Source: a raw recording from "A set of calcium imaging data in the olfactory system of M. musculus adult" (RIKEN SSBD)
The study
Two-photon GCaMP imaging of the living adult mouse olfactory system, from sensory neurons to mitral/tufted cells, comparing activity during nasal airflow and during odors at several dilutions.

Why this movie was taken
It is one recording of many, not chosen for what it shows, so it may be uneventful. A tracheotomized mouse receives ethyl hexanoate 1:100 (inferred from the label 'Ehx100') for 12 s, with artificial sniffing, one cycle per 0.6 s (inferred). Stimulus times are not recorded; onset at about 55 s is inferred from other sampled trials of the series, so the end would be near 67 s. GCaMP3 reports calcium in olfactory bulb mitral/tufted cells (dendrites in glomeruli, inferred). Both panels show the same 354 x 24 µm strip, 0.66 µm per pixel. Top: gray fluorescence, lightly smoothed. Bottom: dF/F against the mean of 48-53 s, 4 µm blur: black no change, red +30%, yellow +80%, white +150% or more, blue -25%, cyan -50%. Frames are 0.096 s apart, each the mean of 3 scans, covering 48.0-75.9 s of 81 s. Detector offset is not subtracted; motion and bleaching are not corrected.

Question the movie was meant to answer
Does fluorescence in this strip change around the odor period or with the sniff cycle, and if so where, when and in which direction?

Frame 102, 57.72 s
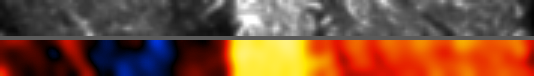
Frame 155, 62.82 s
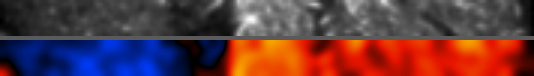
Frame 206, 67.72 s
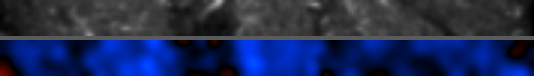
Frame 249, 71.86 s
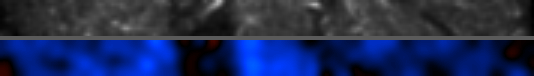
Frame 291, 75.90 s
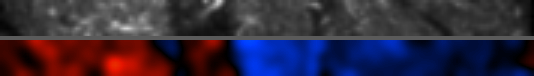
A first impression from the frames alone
Long post-odor depression with a shrunken airflow response in one glomerular field. Seen: after the odor drive ends, calcium falls through its pre-odor level to about 16-27% low and stays there for over 8 s. The sniff swing is usually about 4% (at most 8%), against about 17% before odor. The deficit is deepest on the gap side and stops at the glomerular border. Inference: adapted receptor neurons, lasting presynaptic inhibition or reduced mitral/tufted firing could lower both the level and the airflow response. That would make a strong odor transiently suppress the sniff input of its own glomerulus.

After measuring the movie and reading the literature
After strong odor, glomeruli follow sniffs less
After a 12-second strong odor ends, two neighboring fields of a mouse olfactory bulb drop below their pre-odor calcium level and follow each sniff of plain air much less for several seconds, in four of four trials of the same strip.

What cannot be tested comes first. The movies are four trials of one strip with one odor at one dose, so each field is one case seen four times. There is no airflow-only trial, no flow trace, no recording of sensory axons, and nothing before 48 s. Cause and site are therefore inference.

Seen: before odor, the field beside the gap (A) swings by about 17% with each artificial sniff of plain air. After 12 s of ethyl hexanoate it falls through its starting level at 67.4 s, stays 16-27% low to the end of the movie, and swings by about 5%. The reader's numbers hold. In 4 of 4 trials the swing at 68-71 s is 19-24% of its earlier size.

The one-field reading is too narrow. The left field loses its rhythm almost entirely, to 0.3-0.9%, in 4 of 4, then regains it and ends above its starting level. R2 dips too, from a small rhythm. R1 is an exception: it keeps its swing at first in 3 of 4 trials, and loses much of it only at 71-74 s.

Artefacts explain little. Lateral shift is at most 0.55 px, a bright process in the gap does not dim, and neighboring profiles lose 7-14%. The sniff rhythm continues in the gap and in R1, so the pump had not stopped. The gap rhythm is however 15-23% weaker in 4 of 4, so some loss of flow is possible. The 48-53 s baseline may also not be a true resting level.

In A, lower level and smaller swing may be one change: scaling about half of the fluorescence predicts the later level within about 0.02 in 4 of 4 trials. That simple account fails in the left field, where level overshoots before the swing is restored, and where a similar low level during odor still carried an 8-13% swing.

The likeliest reading is that strong odor leaves airflow drive weaker in some fields for seconds. Adapted receptor neurons are a candidate, because their mechanical responses need cAMP and long-odor habituation was assigned to them; inhibition within the bulb fits about as well, and output can adapt more than input. Whether each glomerulus suppresses its own sniff input is not shown.

The nearest paper opened (Ogg 2015) shows weaker responses to odor minutes later. The plain-air rhythm just after odor was not found in print, but the probable source paper and an odor-afterimage paper could not be read. Airflow-only trials with a flow trace, and axon imaging, would decide it.

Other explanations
1. Airflow stopped or weakened after odor (about 15%). Test run: is a sniff rhythm present elsewhere at 68-71 s? Yes. The gap keeps 11-13% and R1 keeps its swing in 3 of 4 trials; lateral shift at 1.66 Hz is mostly 0.01-0.08 px, so motion is unlikely to make it. In main and other4 the gap shift estimate at 68-71 s is unstable (0.27 and 0.40 px, floors 0.10 and 0.28). Against me: the gap rhythm is itself lower, 77-85% of pre, in 4 of 4. A partial flow loss is therefore not excluded, but it would not give the 76-81% loss in A with none in R1.

2. Bulbar or presynaptic inhibition (about 35%). Fits the field-to-field differences and recovery in seconds; not imaged.

3. Mitral/tufted after-hyperpolarization or depolarization block (about 10%). Not testable here.

4. The airflow response itself declining without odor, or a baseline not yet steady at 48-53 s (about 10%). Frames before 48 s are not shown. Pre-odor A is roughly flat (-0.04 to +0.07 across halves), against a steady decline.

5. Focus or bleaching as main cause (under 5%). Slow lateral shift is 0.55 px or less; the gap process stays within about 6% in three trials and rises 12% in the main movie; band-cell profiles fall 7-14% while A's surround falls about 30-40%. L recovers, and F0 of A is similar in all trials (61-69). Against me: frame correlation within A drops to 0.88-0.97 and a small z shift is not excluded.

6. Indicator nonlinearity at low calcium. May contribute in A. Not enough in L: late in odor, at about 17-20% below baseline, it swings 8-13%; after odor, at about 25% below, 0.3-1.3%.

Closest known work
Nearest opened: PMC4585128, Ogg 2015. GCaMP2 mitral/tufted glomeruli respond less to odor for minutes after 30 s odor, assigned to receptor neurons. Same: prolonged odor depresses later glomerular responses. Left as new: the plain-air sniff rhythm and the level in the first seconds after odor, and their different time course in neighboring fields.

PMC8474650 (opened), Storace: output adapts more than input; 438 of 500 output measurements return to baseline after odor; 2 of 500 show off-activity followed by suppression. Differs: no airflow rhythm measured in the passages read.

PMC7198493 (opened): receptor neurons in slices respond to mechanical puffs through cAMP; knockouts without OMP are silenced. Differs: no odor-then-airflow test in passages read.

PMC8059884 (opened): mitral/tufted suppression often co-occurs with glutamate falling below baseline. Differs: scored up to 500 ms after odor.

PMC6597857 (opened): artificial inhalation; responses to clean air rare; no post-odor loss in passages read.

PMC3610170 (opened): sniff-triggered glomerular responses, sniff bursts at offset.

PMC8369031 (opened): review of receptor-neuron adaptation and recovery in seconds.

PMC7378796 (opened): sniff-locking of input and output.

PMC4672005 (opened): mitral/tufted adaptation during odor.

PMC8275716 (opened): no match for offset or undershoot terms.

Not available: PMC4299258 and PMC3761593, the odor-afterimage paper, the main unread risk to novelty with Iwata 2017.

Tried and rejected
Frozen or repeated frames: none, minimum frame difference well above zero in all four movies. Saturation: 0.05% of pixels. Lateral motion as cause: not supported. Bleaching: rejected by recovery in L. 'One field only': rejected. 'All fields': also rejected, since R1 keeps its rhythm at first in 3 of 4. Sharp zero at the far border: rejected. Pump fully stopped: rejected by the gap and R1 rhythms; partial flow loss remains.

The lock-in measure finds 20-52% swings in A before and during odor, and the preserved gap rhythm, so its low values in L are informative. Phase in A and the gap drifts by about 25-50 degrees over the movie, as a fixed 1.66 Hz reference against a 0.6 s cycle would give; it is continuous, not broken.

A check stopped with an error after the main-movie decoded values; its motion test was redone in a check.

Processing: averaging 3 scans cannot make a before-after difference. Clipping at the contrast floor and the unsubtracted offset change percentages but act alike before and after. Excerpting matters: the choice of 48-53 s as baseline defines 'below baseline', and 0-48 s and 76-81 s are not shown. It does not affect the swing comparison.

